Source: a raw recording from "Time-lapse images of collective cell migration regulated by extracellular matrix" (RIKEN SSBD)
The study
The authors seed human bronchial epithelial (NHBE) or MDCK cells sparsely or as stencil-shaped patches and film them to test how extracellular matrix affects collective migration. Conditions across the collection include a printed fibronectin zone or none, a Matrigel cover or none, and Matrigel locally carved with magnetic beads.

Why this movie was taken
It is the high-density, fibronectin-patterned condition; a recording without the pattern serves as control. Primary NHBE cells were seeded as a dense round patch through a PDMS stencil, since removed. The stencil, soaked in 50 µg/ml fibronectin, printed a coated zone around the uncoated seeding area; beyond that zone the dish is uncoated. No gel cover is described. Single-panel greyscale phase contrast, no fluorescent marker, 4x objective, 5.66 µm per pixel (field 3623 x 2718 µm), fixed contrast. 289 frames, 5 min apart, 0 to 24 h; time 0 is the start of recording, and its delay after seeding is unknown. No stimulus during recording is documented. Fibronectin is not visible and its outer boundary is not recorded. The fixed dark lines at left and right are probably dish marks tracing the stencil edge (inferred).

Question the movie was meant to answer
How do the shape, extent and position of a dense cell patch behave over time on a dish with a printed fibronectin zone?

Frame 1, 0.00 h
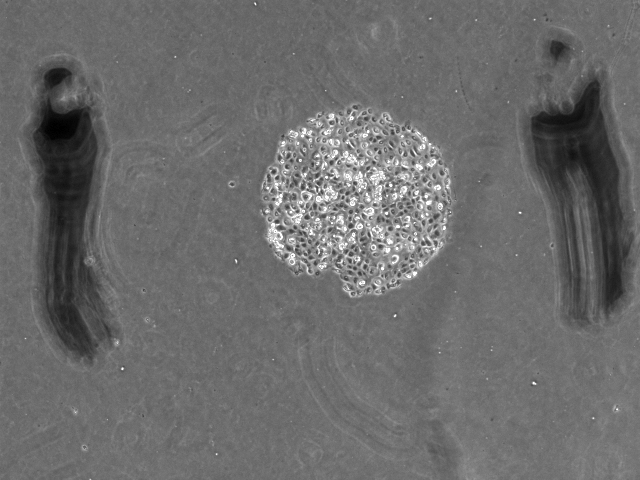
The system is a crowded island of primary human bronchial epithelial cells, joined by cell-cell adhesions and gripping the dish through integrins. Each cell can extend actin-driven lamellipodia, pull on matrix such as fibronectin, and transmit force to its neighbours. In other epithelia, removing a barrier gives the edge cells free space and turns them outward, and cells behind follow through their junctions; how far the sheet goes depends on traction from the substrate balanced against contractility and cohesion within it. Here the cells sit on uncoated dish with printed fibronectin just outside, so the experiment asks whether a ring of better adhesion lets the patch spread, hold its position or drift as a group.

At the start the island is still a compact disc about 1.1 mm across, keeping the stencil's outline apart from a notch in its lower margin where cells are missing. Most cells are attached and packed edge to edge as small polygons. Many phase-bright round bodies lie among or on top of them, probably unattached, dying or dividing cells, which one frame cannot separate. The border is only slightly scalloped, with no broad lamellipodia or leader-cell fingers resolved at this magnification, so outward migration has barely begun, if at all.

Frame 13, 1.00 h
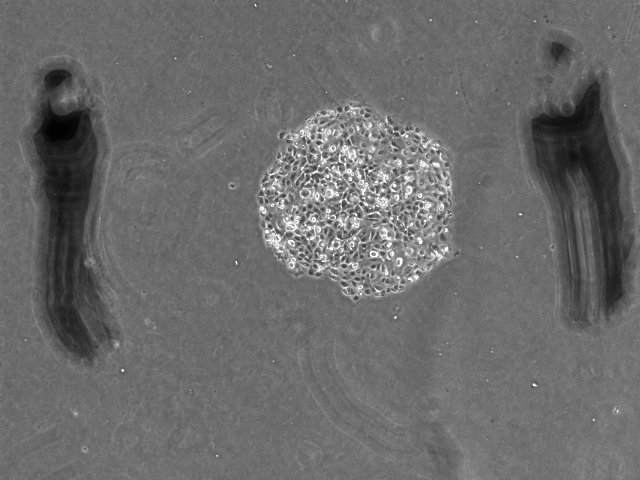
The patch is starting to loosen and spread, slowly and unevenly. Edge cells have crept outward by roughly 20-35 µm, about a cell width, along the left and top margins, with less advance below and almost none along the middle of the right margin. Single cells now protrude at the upper left and lower right, and the lower notch has become shallower as neighbouring cells move into it. At the top, border cells have put out thin, fan-shaped lamellipodia whose ruffled rims are just resolved; other border cells probably do the same below the resolution here. They are pulling on newly reached substrate, possibly the printed fibronectin, though this small advance cannot show that fibronectin is responsible.

Inside, the clusters of phase-bright round bodies have thinned, especially near the centre, while more cells look dark, angular or elongated. Some late-settling cells have probably flattened into the layer; others may have detached or broken up. The interior is therefore rearranging while the island stays cohesive and nearly round, with no multicellular fingers and no clear drift as a whole.

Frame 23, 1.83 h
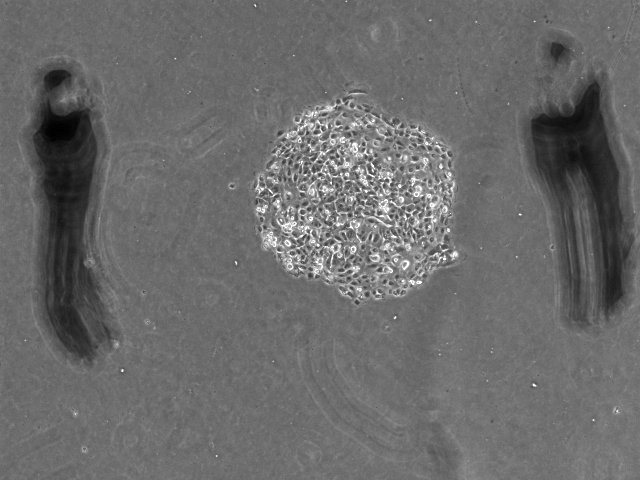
The patch is now spreading on nearly all sides, and a few border cells are becoming strongly migratory. Its left, lower and right margins have each moved outward by about 20-30 µm, so the right side has joined in; with opposite edges advancing, this is expansion and not drift of the island. At the top, one border cell lies crosswise to its direction of travel and moves steadily outward, about 50 µm in 40 minutes, behind a broad, thin lamellipodium that reaches some 45 µm ahead of its body. It opens a gap to the cells directly behind, but one end still lies against a short chain of border cells, so it has probably loosened some junctions and kept others. At the lower right, several cells form a short projection with a smooth fan-like rim, the first multicellular bulge, while the rest of the border remains cohesive.

Inside, many cells are more elongated and angular, though clusters of round bright bodies persist at the lower left. The border cells probably now have good integrin grip outside the seeding area, consistent with printed fibronectin but not proof of it.

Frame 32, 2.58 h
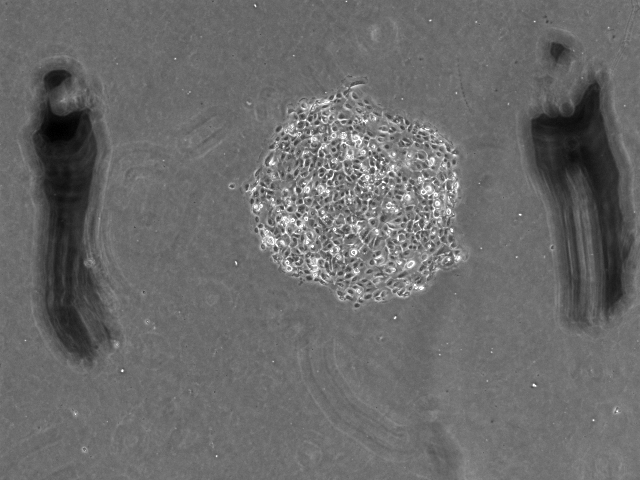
The patch keeps expanding as a cohesive sheet, and the top border cell now looks like a leader. It has moved outward another 40-50 µm in 45 minutes, roughly 1 µm/min, still lying crosswise behind its lamellipodium. The cells behind have advanced at least as far, closing most of the gap and drawing that border into a blunt point, with the leader joined to them at one end. The followers are probably pulled through junctions, crawling themselves, or both.

The left and right margins have each advanced about 20-30 µm and the lower one somewhat less, so the patch is still growing without clear drift. The lower-right projection has moved only about as far as the border around it and has lost its distinct fan-like rim, so its early lead has not continued.

Inside, cells in the lower centre have elongated side by side and cells at the upper right have spread and flattened, consistent with tension and loosening crowding as the border yields space.

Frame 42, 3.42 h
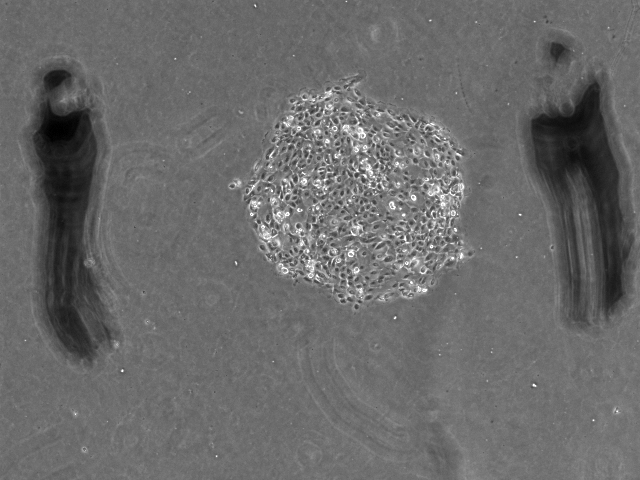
The patch continues to spread as one connected sheet, and its leading point at the top is slowing. The leader has advanced only about 25-30 µm in 50 minutes, roughly half its earlier pace, and has turned from lying crosswise to lying obliquely. The cells behind still reach it through a narrow neck, consistent with junctions or trailing tension holding it back, though reorientation or weaker grip could also slow it. The left and right margins have each gained about 25-35 µm and the lower one less. The lower-right projection has lengthened again by about 40 µm, partly reversing its earlier stall.

Inside, spreading has become lopsided: the left half of the layer streams upward by about 35 µm and the right side moves outward by a similar amount, while the lower part barely moves. Bright outlines and scattered round bodies have faded over much of the centre, leaving flatter, more widely spaced cells. Migration has probably relieved crowding by letting cells occupy more area.

Outside the left margin, the lone dark cell present since the start has gained a bright neighbour. That second cell left the sheet's border half an hour earlier and crawled out to it, so a border cell can already break free of its junctions.

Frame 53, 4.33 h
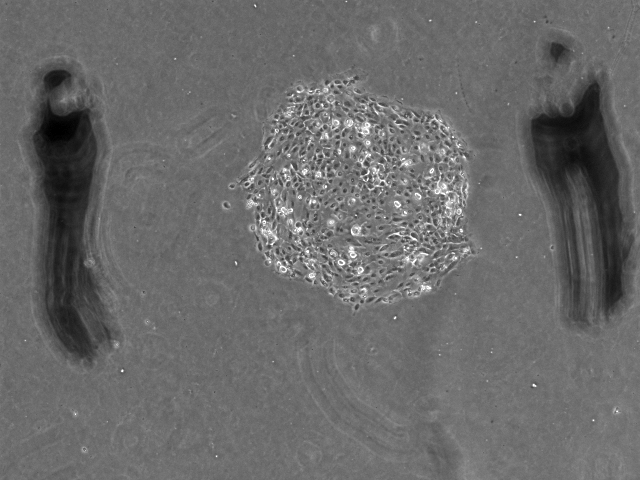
The patch is now concentrating its outward movement into particular sectors, and most of its interior has started to flow toward one side. The left half of the layer streams upward by about 50 µm into the upper-left shoulder, the right half moves up and to the right by about 30 µm, and even the lower part slides rightward. The sheet is still widening, but this one-sided flow is the first sign of a net drift.

On the left, border cells have formed a narrow multicellular point reaching roughly 70-80 µm beyond the earlier margin, while the border just below has barely moved. Cells behind this point are elongated along its direction, suggesting that pulling from the front, their own crawling, or both draws them into a file. The upper-left shoulder and right margin have also advanced.

The top leader has essentially stalled, still joined to the sheet, so leading is not a lasting advantage; restraint by followers or weaker local traction could explain this. Inside the lower-right border, cells have lengthened side by side toward the persistent projection, consistent with tension and coordinated streaming.

Outside the left margin, the cell that had left the border has crawled past the fixed dark cell and on down the side of the patch, so a single cell can travel freely without the sheet.

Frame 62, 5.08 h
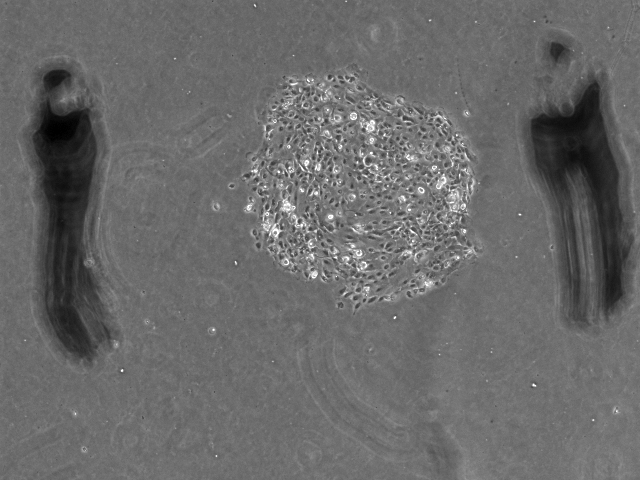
The patch has begun to shift as a group, up and to the right. Cells throughout the layer, from the lower border to the top, have moved about 20-35 µm that way in 45 minutes, and area growth has slowed sharply. The lower-left border has already withdrawn by about 40 µm, leaving a bright cluster and two rounded cells outside it; these cells stayed in place, so they probably kept their grip on the dish while their junctions with the moving sheet gave way.

On the left, the narrow point has withdrawn into a blunter edge as the file behind it shortened, so this projection was short-lived. The lone dark cell just beyond it, never part of the sheet, has not moved. At the top, the leader has gained about 30 µm, but the upper-left shoulder has advanced more, turning the point into a broader front. The right margin has also moved out roughly 30 µm.

Round bodies are also leaving the patch. One travels away beyond the lower left at about 10 µm/min, far faster than the border crawls, so it is probably drifting unattached; another separates from the upper-right edge. Inside, bright bodies continue to thin centrally, and this visible loss supports detachment as one cause besides flattening.

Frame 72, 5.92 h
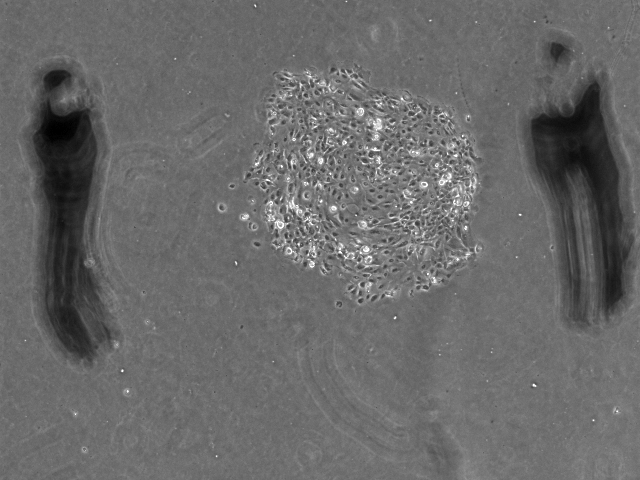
The patch is now moving as a group at full pace, with expansion almost stopped. The whole layer travels up and to the right at about 45 µm/h, at much the same speed from its lower border to its top, while the dish marks stay fixed. Its lower and lower-left borders have pulled inward by roughly 40-60 µm or more, and the top leader and right margin have gained about 10-35 µm. Round bodies carried on the interior layer have mostly moved the same way, so the cells beneath them are moving too.

At the withdrawing border, several cells remain almost in place and are now clearly separated from the sheet. Their neighbours probably kept cohesion and lost grip on the dish, while these cells held their adhesions and lost their junctions. Contraction across the sheet, stronger traction on the opposite side, or both could cause this; the adhesion difference is not visible.

The patch is not rigid: the lower-right projection stays anchored at its tip, with elongated cells behind it, and a notch has opened beside the top leader. Whether this imbalance becomes lasting migration is not yet clear.

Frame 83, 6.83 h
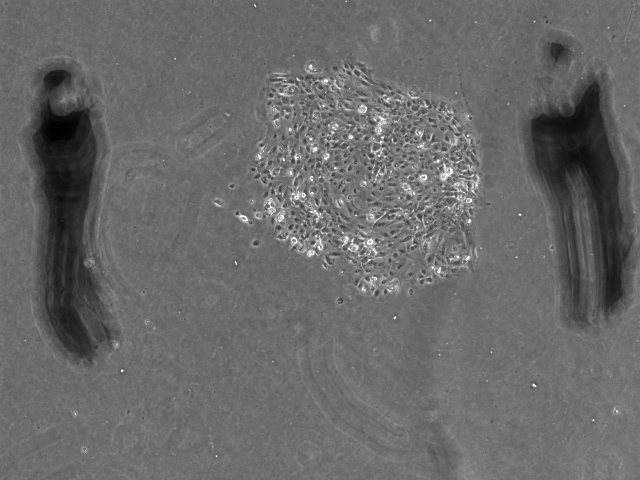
The group movement has persisted, with the lower and left parts of the sheet slightly outpacing the leading side. The lower and left borders have withdrawn another 40-50 µm. The lower and central layer has moved about as far, up and to the right, and the layer near the top about 35 µm, so the sheet is mostly being carried along and shortens by only a per cent or two. The old leader point at the top has almost stopped, but the border to its right has advanced about 40 µm. This pattern fits contraction within a cohesive sheet that is also crawling on its leading side; one need not exclude the other.

Adhesion remains patchy. Cells stranded outside the left and lower borders have mostly held their places, and another has been left near the left edge. Some strandees elongate or shift slightly, so they are probably still active. The lower-right tip has now pulled back and blunted, suggesting that its anchorage yielded too, though cells behind it remain stretched. The upper-left shoulder instead spreads sideways by about 25 µm, and cells have partly filled the notch beside the leader.

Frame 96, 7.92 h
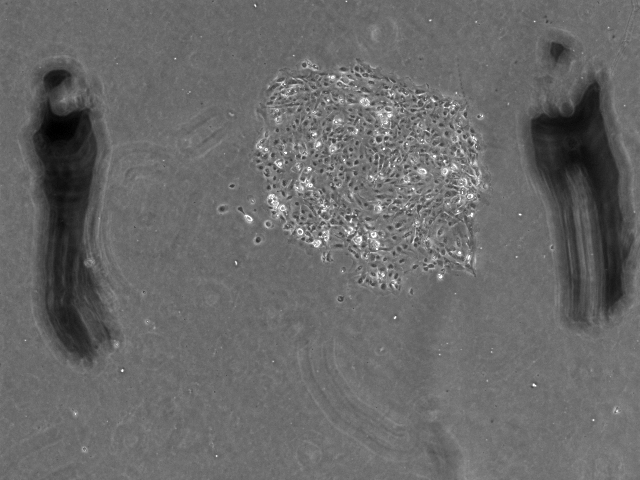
The sheet is still drifting up and to the right, but its leading side has slowed, so the layer now shortens a little faster. The lower and central parts have moved about 40 µm, while the layer just behind the top border has moved about 30 µm and some of it hardly at all. The lower-left border has retreated up and to the right by roughly 50 µm. The old top leader has made almost no net gain, although the border to its right has advanced about 50 µm. Cells near the upper-left border lie nearly parallel to the edge, as might happen if they are being crowded against a slow front, though their own crawling could also align them.

The sheet is held or pulled elsewhere. The lower-right tip has extended again by about 25-35 µm and sharpened, so its earlier blunting was not lasting loss of grip. Long, straight cells along the hollow border above it suggest tension between this anchor and the retreating sheet. The right margin has advanced unevenly.

Some stranded cells are still active: one outside the left border has moved about 45 µm toward the sheet, and its bright neighbour has drawn out a thin tail.

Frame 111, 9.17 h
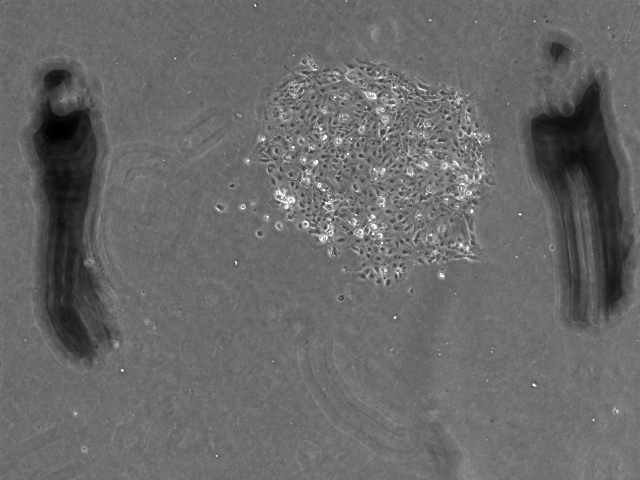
The sheet is still moving as a group, and its upper part has turned more to the right while the lower part keeps moving mainly upward. During this turn the lower-right tip pulled back about 80-90 µm, mostly in the first half hour, and the border beside it is now nearly flat. The tip probably lost grip after being held under tension; whether its release allowed the turn cannot be told. Straight cells still bridge the hollow border above it, so that corner remains stretched.

A bright cluster riding near the lower-left border has moved about 65 µm, mainly rightward, and a body in the upper interior has moved about 50 µm up and to the right. The right margin and the right half of the top border gained roughly 30-50 µm, while the old top leader and the lower lobe shifted about 20 µm or less. Because the rear still outpaces the front, shortening continues alongside drift. Top-border cells have lengthened parallel to the edge, perhaps under tension along it or from crowding.

Outside the left border, the stranded cell with a tail withdrew it and rounded up, so its extension did not become sustained crawling.

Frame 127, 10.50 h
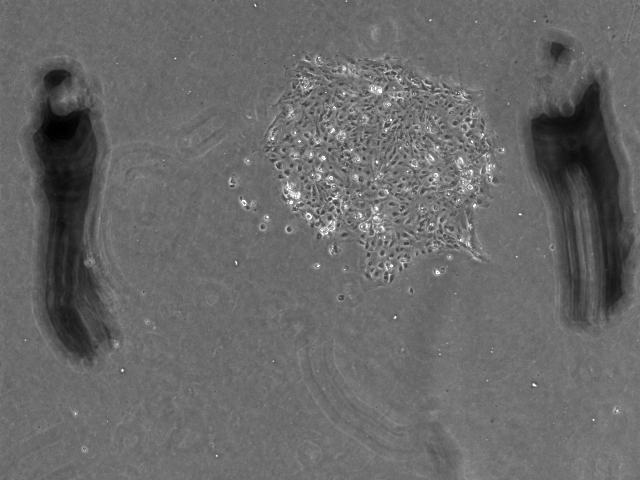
The sheet is still moving up and to the right, and its right side is regaining grip at two corners. The lower-right tip has extended again by about 50 µm and sharpened, so the earlier release was another turn in a grip-and-slip cycle rather than lasting loss of anchorage. A second point has drawn out by roughly 80-100 µm at the upper-right corner. Between the lower-right tip and the lower lobe the border has hollowed into an arch, as expected when a contractile edge is suspended between anchors.

The rear keeps yielding: the lower-left cluster has moved about 60 µm, the left border has withdrawn by about 50 µm, and the lower lobe has narrowed from its left. The top border has started to move again, gaining roughly 20-50 µm along its length, and the right margin about 35 µm. Front and rear now travel at nearly the same speed, so shortening is fading. Many central cells are now elongated, perhaps aligned by tension or streaming.

Outside the left border, one stranded cell has travelled about 150 µm behind a fan-shaped front, so it was crawling, showing that cells can move without the sheet.

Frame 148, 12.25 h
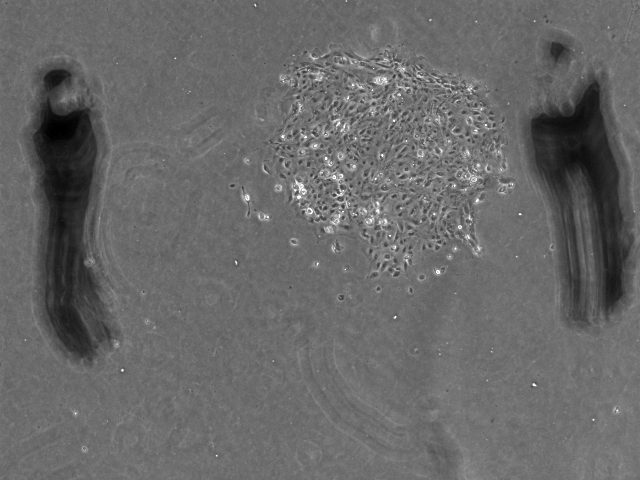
The patch is now moving more as a whole, mainly because its rear has slowed to the pace of its front. The rear layer, which had been moving at about 40-50 µm/h while the sheet shortened, has dropped to about 25-30 µm/h, while the layer behind the leading borders keeps about 30 µm/h. The top border has advanced up to about 50-60 µm near its middle, carrying a bright body just behind it by about 50 µm, mainly upward. The upper-right margin has gained roughly 40-100 µm, absorbing most of the pointed corner into a broad front, while the lower-left cluster has shifted only about 40 µm. Net shortening has therefore ended: the rear may be gripping again or its contraction easing, and steady front traction continues, though none of these is seen directly.

Grip remains uneven. The lower-right tip held until late, then retreated about 40-50 µm, while the mid-left border has stayed nearly fixed and drawn into a point. Elongated central cells still align obliquely toward the upper right, consistent with streaming or tension.

Outside the left border, one stranded cell, or possibly two end to end, has stretched to about 150 µm, so strandees remain adherent and active.

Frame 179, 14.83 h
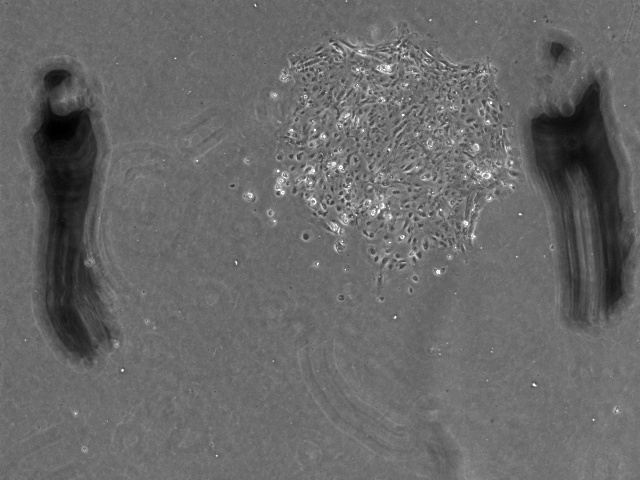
The sheet is still migrating as a group, and its front now pulls ahead at a few points instead of being crowded from behind. The top border has advanced up to about 100 µm near its middle and the upper-right corner by a similar amount, both drawn into points. Between them the border has become a concave arc lined with elongated cells, the shape expected if contractile edge cells are suspended between sites of strong traction. A body riding just behind the top border has moved about 70 µm, while those further down have moved roughly 30-50 µm, so the earlier shortening has stopped and the upper sheet may be stretching.

The rear continues to let go: the mid-left point has pulled back about 50 µm, and the lower-right tip has retreated and thinned. Most of the lower lobe has moved upward, but one cell stayed near its old position and elongated outward, probably still adherent.

Outside the left border, the long stranded cell has shortened and rounded, so that stretch was temporary.

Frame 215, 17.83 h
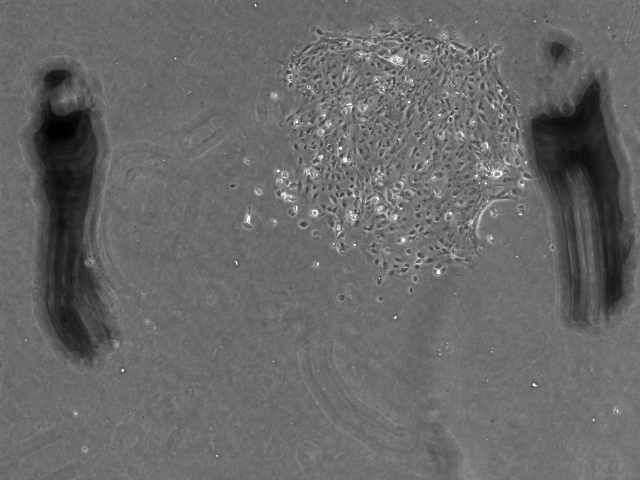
The patch is now stretching between several fronts, so it is widening and lengthening as well as migrating. The upper-left shoulder and upper-right corner have each advanced roughly 80-110 µm, overtaking the slower middle of the top border and filling most of the hollow between the earlier points. A bright cluster riding behind this front moved about 80 µm up and to the right, while the layer of the lower lobe has stopped rising and slides about 40 µm to the right.

The lower lobe has thus stopped withdrawing and spread rightward, joining the lower-right tip, which has regained ground. Above it, the straight border has become a smooth, deep arch as its two ends moved outward faster than its middle. Its bright rim fits edge cells under tension between anchors, perhaps through an actomyosin cable, which is not visible here; other epithelia favour such purse-string contraction at concave edges and lamellipodial crawling at convex ones (PMC12527913).

The mid-left rear retreated a further 60-100 µm, leaving round cells behind. Two stranded cells passed each other outside it, each crawling about 150 µm: one moved down alongside the patch trailing a tail, the other upward. The wider cell spacing suggests spreading, though proliferation could add area.

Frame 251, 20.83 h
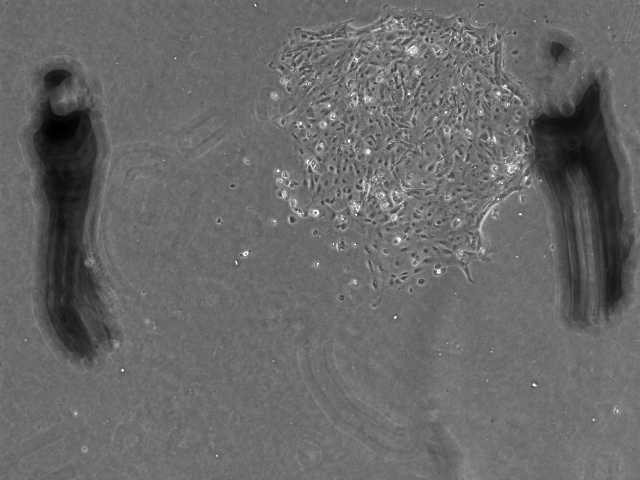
The sheet is still expanding in several directions, with its centre drifting up and to the right while the lower lobe holds. The middle of the top border has moved about 80-100 µm, regaining the lead, and the upper-right corner a similar distance. The upper-left shoulder has turned outward to the left by roughly 80 µm, so that side is no longer simply a withdrawing rear. A bright cluster behind the top front moved about 110 µm, mainly rightward, and one near the right margin about 85 µm, while the lower lobe kept its place. Cells have probably spread under this divergent pull, with proliferation possibly contributing.

New concave edges lined with elongated cells hang between the advancing points. The lower-right arch has become shallower as its middle advanced roughly 30-45 µm, so its tension does not prevent spreading, and a cell spike beside it has extended about 80 µm and persisted.

The round cells left behind barely moved, but the isolated tailed cell travelled almost 200 µm, still without the sheet. Its tail drew out into a thin thread that then parted, and a small dark body at the far end moved off the opposite way; this may be the severed tail or a second small cell that had been attached.

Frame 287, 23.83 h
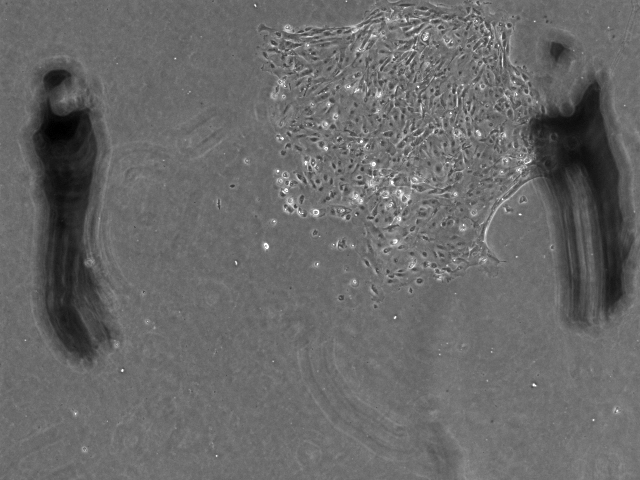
The sheet ends the recording as a broadly spreading monolayer, because even its former rear has regained ground. The upper-left shoulder has advanced roughly 170 µm outward, and the left border below it has moved out to the round cells it had abandoned, which stayed put. Renewed traction or relaxed contraction could explain this reversal; deposited matrix is possible but unseen. Meanwhile the right margin has spread about 100 µm onto the dish mark, and bright bodies behind the top and right fronts have moved similar distances. The lower centre barely moved, so opposite sides are stretching the layer. The top front now reaches the field's edge, so its full advance is hidden.

Tension remains visible in the smooth lower-right arch, which deepened as its upper end advanced. The spike beside it did not persist: it withdrew early, and another later extended rightward. The isolated cell rounded up but still moved about 110 µm toward the patch.

Over the day, the compact disc became a larger, displaced, irregular sheet. A patch recorded without the pattern also drifted and more than doubled its area in 24 h, so fibronectin's role in this outcome remains unproven.

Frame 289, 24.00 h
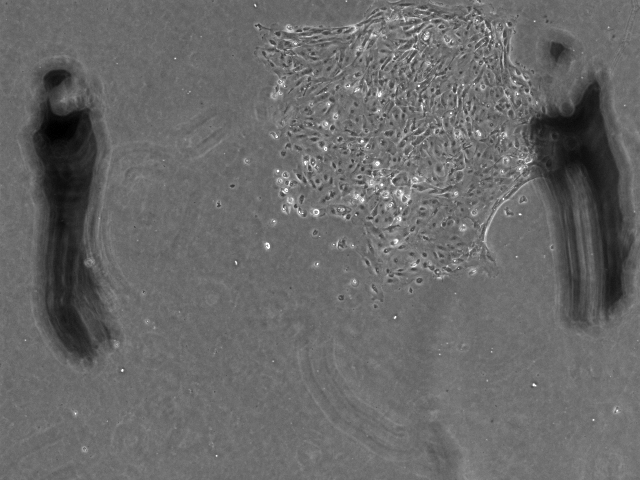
The sheet's overall shape holds over these last ten minutes, while its border keeps gripping and slipping locally. At the lower-right tip, the outward spike has withdrawn by roughly 50 µm, much faster than the sheet migrates, so its adhesion to the dish probably failed and contraction pulled it in. The smooth arch beside it keeps its curve. Recoil would be expected within minutes if the spike had carried much of that tension, so other adhesions at the corner probably anchor the arch.

The upper-left point has crept outward by about 20 µm, continuing the spreading there. One round bright cell at the left border has shifted outward about 30 µm, mostly in the first five minutes, then stopped; it was probably loosely attached and displaced by its neighbours or by fluid. Most other round cells there stay put, and the lower lobe barely moves. Spreading, tension and patchy grip thus continue as the recording ends, with no settled final shape.

